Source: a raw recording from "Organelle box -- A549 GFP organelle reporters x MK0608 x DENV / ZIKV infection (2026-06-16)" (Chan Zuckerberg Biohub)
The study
Live A549 human lung adenocarcinoma cells, each well carrying one GFP organelle marker and one mCherry virus reporter, were filmed with or without infection (dengue or Zika, matching the reporter), and with MK-0608, an inhibitor of viral genome replication, or its solvent DMSO.

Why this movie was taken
It is one of 16 fields of the dengue plus DMSO (vehicle) condition for this marker; companion wells are uninfected or MK-0608-treated. Nobody chose it for what it shows. Top left: GFP-TOMM20, mitochondrial outer membrane, a maximum projection that may not span the cells' whole depth. Top right: label-free phase, one plane. Bottom left: mCherry pAL40, a dengue infection sensor; from general knowledge, not the record, such sensors are anchored in the endoplasmic reticulum and move into the nucleus once cut by the viral protease. Bottom right: merge, GFP green, mCherry magenta. Spinning-disk confocal, 0.353 µm per pixel; four frames at 0, 6, 12 and 18 h after the first. Virus was added a few hours before filming; dose not given. Contrast is fixed, gamma 0.7; bright parts can saturate. Bleaching, drift and focus are uncorrected, and cells can move, divide or detach unseen between frames.

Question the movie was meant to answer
Do the sensor's distribution, the mitochondria and the cells' appearance or number change over 18 h in this dengue plus DMSO well, and if so, when and in which cells?

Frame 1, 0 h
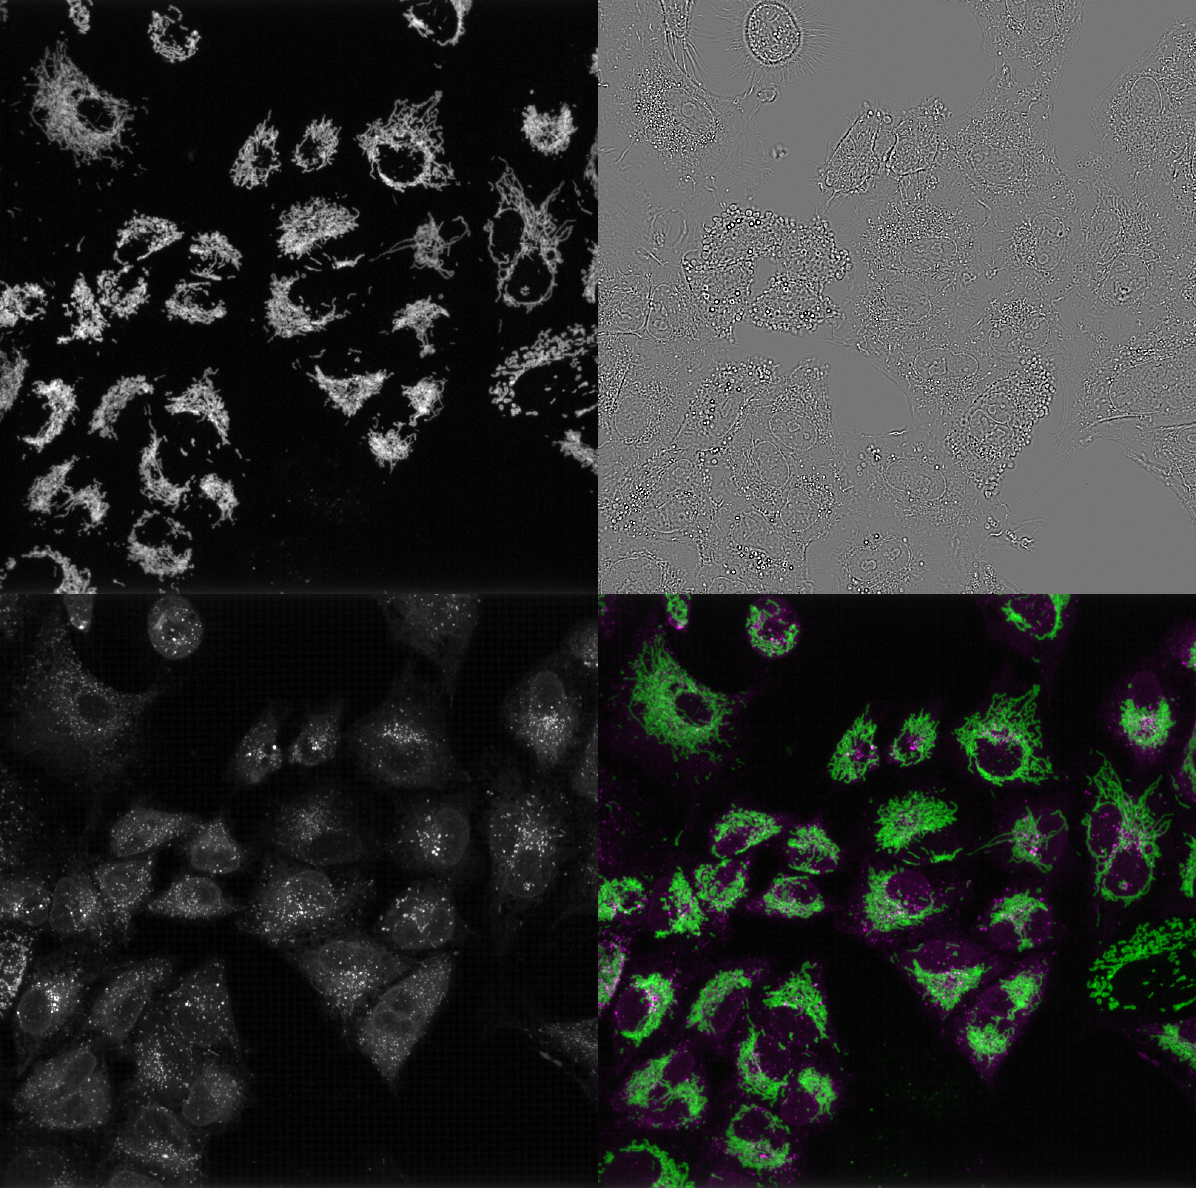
These A549 lung epithelial cells carry two reporters: TOMM20-GFP marks the mitochondrial outer membrane, and the pAL40 sensor should report dengue protease activity. Dengue translates its RNA at the endoplasmic reticulum and remodels those membranes into replication sites. In a related sensor the viral protease NS2B3 cuts a fluorescent protein from the ER, and the fragment enters the nucleus [PMC9640912]. DMSO should leave replication uninhibited, so the film asks which cells convert the sensor, and whether mitochondria and survival change too.

A few hours after virus addition, most cells are still attached and spread, with tubular mitochondria crowded around or to one side of the nucleus. One cell at the right edge instead has short, thick, separate mitochondria and almost no sensor signal, so its fragmentation cannot be tied to infection. A few spread cells carry neither reporter, and infection in them would go unseen. The sensor forms a faint haze with perinuclear puncta, possibly lysosomal or aggregated mCherry. The large upper-left cell has a nucleus at about half its cytoplasmic level, while several others have nuclei as bright as, or slightly brighter than, their cytoplasm. Uninfected companion wells show the same haze, puncta and faint nuclei, so this is the sensor's resting state rather than evidence of cleavage. One rounded cell held by fine retraction fibres may be dividing or detaching. Several cells are edged with refractile vesicles or blebs; uninfected wells contain some too, so this stress need not be viral.

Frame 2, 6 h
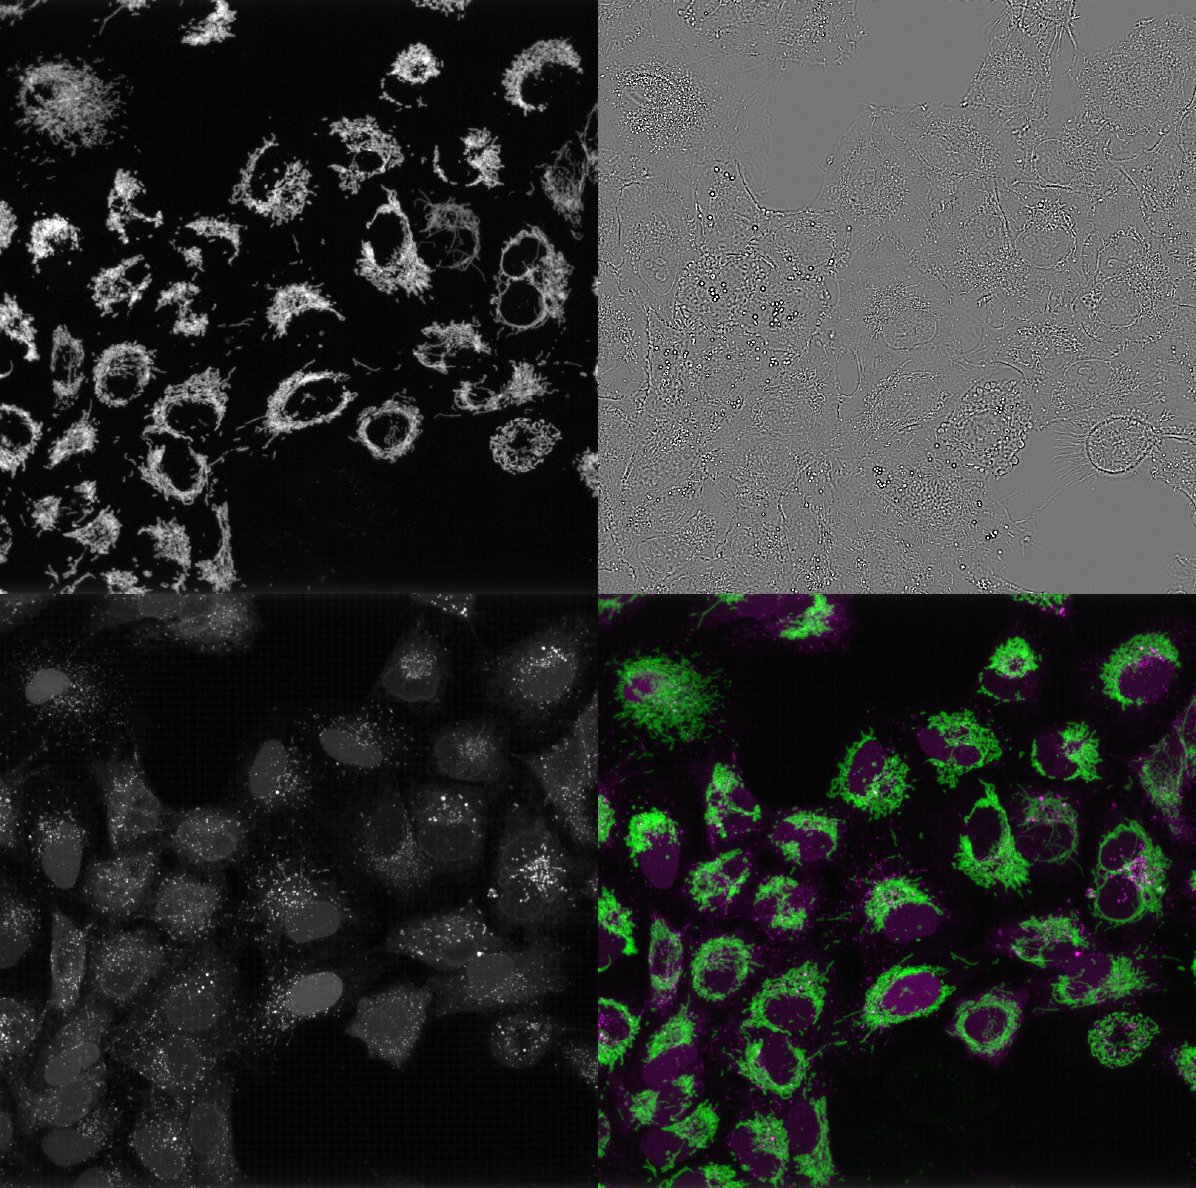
The sensor's mCherry is now building up in the nuclei of some cells, as expected if dengue protein has been translated and its protease is releasing the fragment from the ER. The clearest case is the large upper-left cell, whose nucleus has gone from about half its cytoplasm's brightness to several times above it. An oval cell below the centre is about as bright, and several others are evenly but more weakly filled. Conversion is sparse: only about five of 28 nuclei clear enough to measure exceed three times their surroundings. The binucleate-looking cell at the right keeps strong perinuclear puncta but only weak nuclear signal, probably because infection is later or absent there. Faint nuclei remain ambiguous, since uninfected wells have them too, but strongly filled nuclei over a cleared cytoplasm are not typical of those wells. In a related sensor, nuclear entry began about 8 h after infection [PMC9640912], which fits this onset.

Mitochondria in the brightest converters are still tubular and gathered round the nucleus, so conversion is not yet accompanied by obvious fragmentation. A newly rounded cell with retraction fibres has short mitochondria, which mitosis could also explain. Cells have not become fewer, and the refractile fringes have mostly thinned, except on the cell with ring-shaped mitochondria below the centre. The early blebbing therefore did not lead to widespread loss.

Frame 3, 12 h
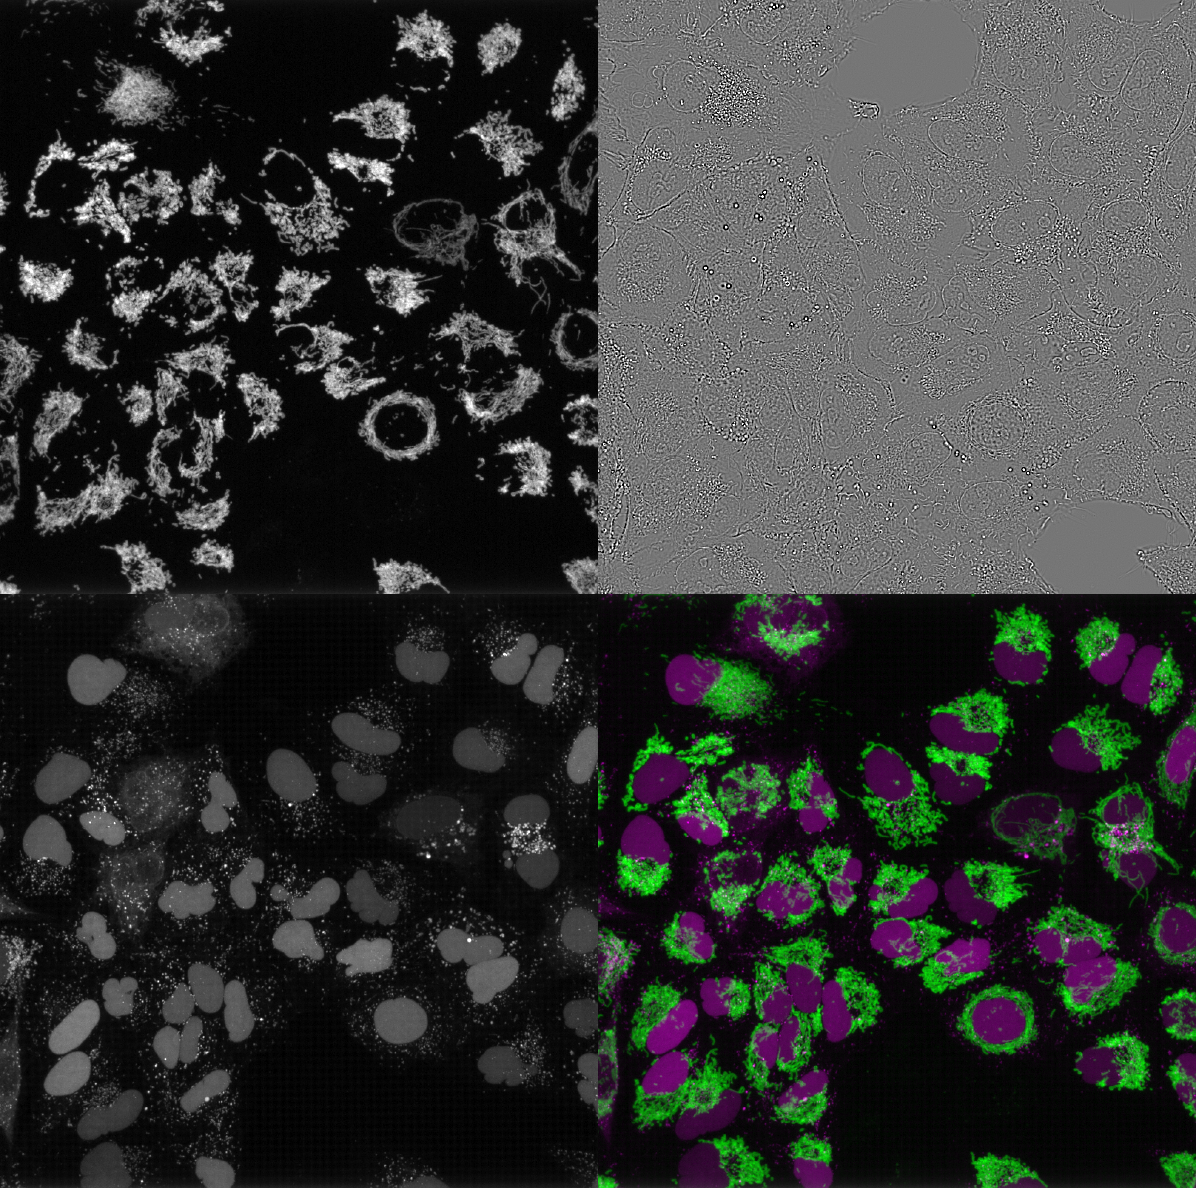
Between 6 and 12 h the sensor has converted across most of the field, probably because viral protease has now accumulated in nearly every cell that carries it. About 41 of 45 measurable nuclei now stand well above their surroundings, while the cytoplasmic haze drops. In uninfected wells the haze instead strengthens and nuclei do not fill broadly, so leakage or rising expression cannot explain this. In a dengue field given MK-0608 far fewer cells have filled by now, which fits a signal that depends on replication. The cell with ring-shaped mitochondria below the centre had diffuse sensor at 6 h; its nucleus is now about 2.5 times brighter and its cytoplasm almost empty. The binucleate-looking cell at the right has gained signal in both nuclei, favouring delayed over absent infection. The dim-mitochondria cell beside it is partly filled. A few cells, including the large one at the top and two at the left, still hold diffuse sensor.

Many converted nuclei are now notched or lobed, with mitochondria packed against the concave side. In A549 cells infected with the related West Nile or Zika viruses, replication vesicles gather on one side of the nucleus [PMC13288479], and something similar may be pressing here, though it is not labelled. Some lobed nuclei and one-sided mitochondria also occur in uninfected wells, so the viral link is unproven. Mitochondria remain largely tubular. Reporter-bearing nuclei have risen from about 41 to 49, so conversion precedes any obvious death.

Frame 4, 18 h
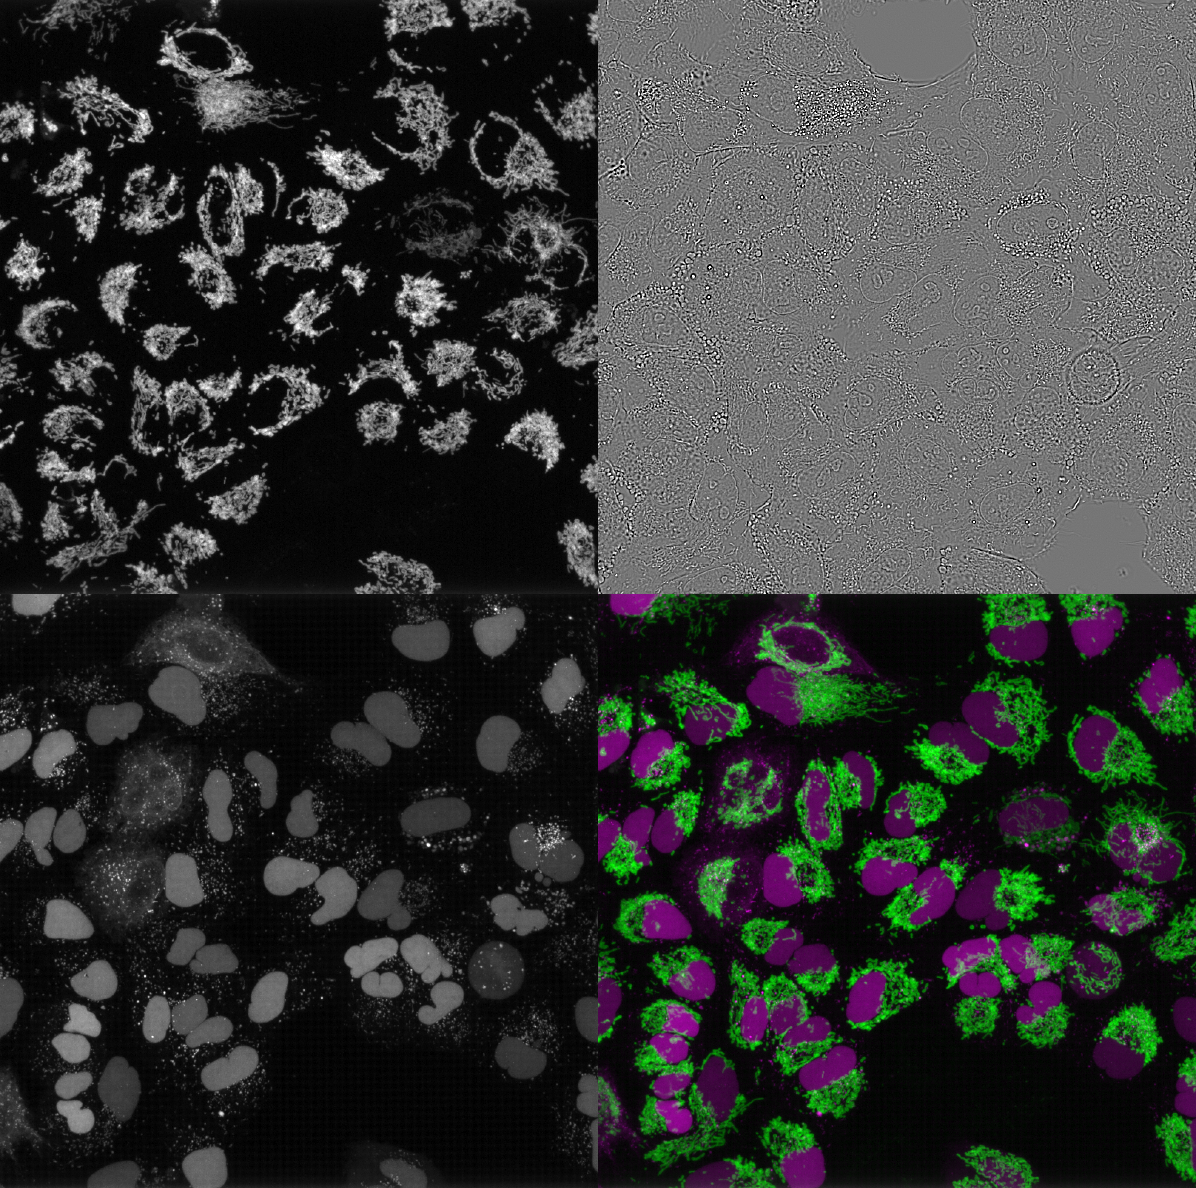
Conversion is now nearly complete, and the few cells still holding out look genuinely different. The dim-mitochondria cell right of centre, already partly filled at 12 h, has nearly doubled its nuclear signal and lost most of its cytoplasmic haze. The large top cell and two at the left still keep diffuse sensor, and a cell cut by the lower left edge does too. They are probably uninfected, at an early stage or blocking replication, and they look like cells in uninfected wells, where sensor stays diffuse. The upper of the two left holdouts has an irregular, lobed-looking nucleus, so lobing does not require conversion.

Converted cells probably still divide. Two bright oval nuclei near the lower left have given way to four bright ones of roughly half the area. Small, partly lobed nuclei now cluster where the ring-mitochondria cell was, though migration could contribute. A rounded cell at the right has sensor spread through its body, as expected if its nuclear envelope has opened in mitosis; early death is possible.

Refractile vesicles have returned along the margins of several cells, including the dim-mitochondria converter and the binucleate-looking cell. This may be renewed surface or membrane stress, but similar fringes come and go in uninfected wells, so it cannot be assigned to dengue. Mitochondria remain mostly tubular, much as in uninfected wells, and reporter-bearing nuclei have risen to about 56. By 18 h, protease activity has outpaced any obvious mitochondrial fragmentation or cell loss.

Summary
Dengue translates its proteins at the ER, and there its protease probably cuts the pAL40 sensor, freeing mCherry to enter the nucleus. DMSO should leave replication uninhibited. At 0 h most A549 cells held the sensor as diffuse haze and perinuclear puncta, with nuclei dim or only slightly bright, as in uninfected wells. By 6 h a few nuclei, including that of the large upper-left cell, had filled strongly. Between 6 and 12 h nearly all did, while cytoplasmic haze fell, so existing sensor was probably relocating. By 18 h a dim-mitochondria late converter had filled further, but three clear holdouts, and a fourth at the field's edge, still kept the sensor diffuse.

TOMM20-marked mitochondria stayed mostly tubular and often packed beside nuclei, many of which became notched or lobed. One-sided mitochondria were already present at 0 h and occur in uninfected wells. Refractile blebs thinned by 6 to 12 h, then vesicles returned at the margins of several cells by 18 h. Nuclei became more numerous; division probably contributed, though migration could too. Infection signalling therefore ran well ahead of visible damage.

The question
The movie answers partly. The sensor's change is clear: sparse strong nuclear filling at 6 h (about 5 of 28 measurable nuclei), widespread by 12 h (about 41 of 45) and slightly more at 18 h, with holdouts at the top and left. The companion fields examined support a viral cause: two uninfected DMSO fields and one uninfected MK-0608 field showed no wave of nuclear filling and a strengthening haze, while one infected MK-0608 field converted later and left many cells diffuse at 18 h. A second dengue plus DMSO field converted on a similar schedule. Mitochondria show no widespread fragmentation, and a coarse length measure found no consistent difference from uninfected fields. Dengue protease can cut mitofusins and impair fusion in A549 cells [PMC4696832], so a subtler effect is not excluded. Reporter-bearing nuclei rise from about 38 to 41, 49 and 56, although unseen losses are possible. A few cells carry neither reporter and cannot be scored. Fields of one well are not independent replicates, and six-hour gaps hide each cell's exact timing.

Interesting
1. Holdout cells remain unconverted beside converted neighbours at 12 and 18 h. They may have escaped infection, or may be restricting replication through interferon signalling. The pattern is clear, its cause unknown. Staining for viral RNA, NS3 and interferon-induced proteins, with and without a JAK inhibitor, would separate these.

2. Many nuclei look kidney-shaped or lobed once the sensor converts, with mitochondria in the concavity. One-sided clusters of replication vesicles, described in A549 cells with West Nile or Zika virus [PMC13288479], may be pressing on them. However, some lobed nuclei occur in uninfected wells and in one unconverted holdout, and filling makes the outline easier to see. I am confident of the shape, with low confidence in a viral link. Compare nuclear shape with a DNA stain at matched density in uninfected and MK-0608 wells, adding ER and lamin labels.

3. Converted cells probably divide: at the lower left, two bright nuclei became four of about half the area. Small, partly lobed nuclei also cluster at 18 h near the earlier ring-mitochondria cell. That could be abnormal mitosis, or neighbours moving in; confidence is low. Filming every 10 minutes with a histone marker would show lineage and spindle errors.

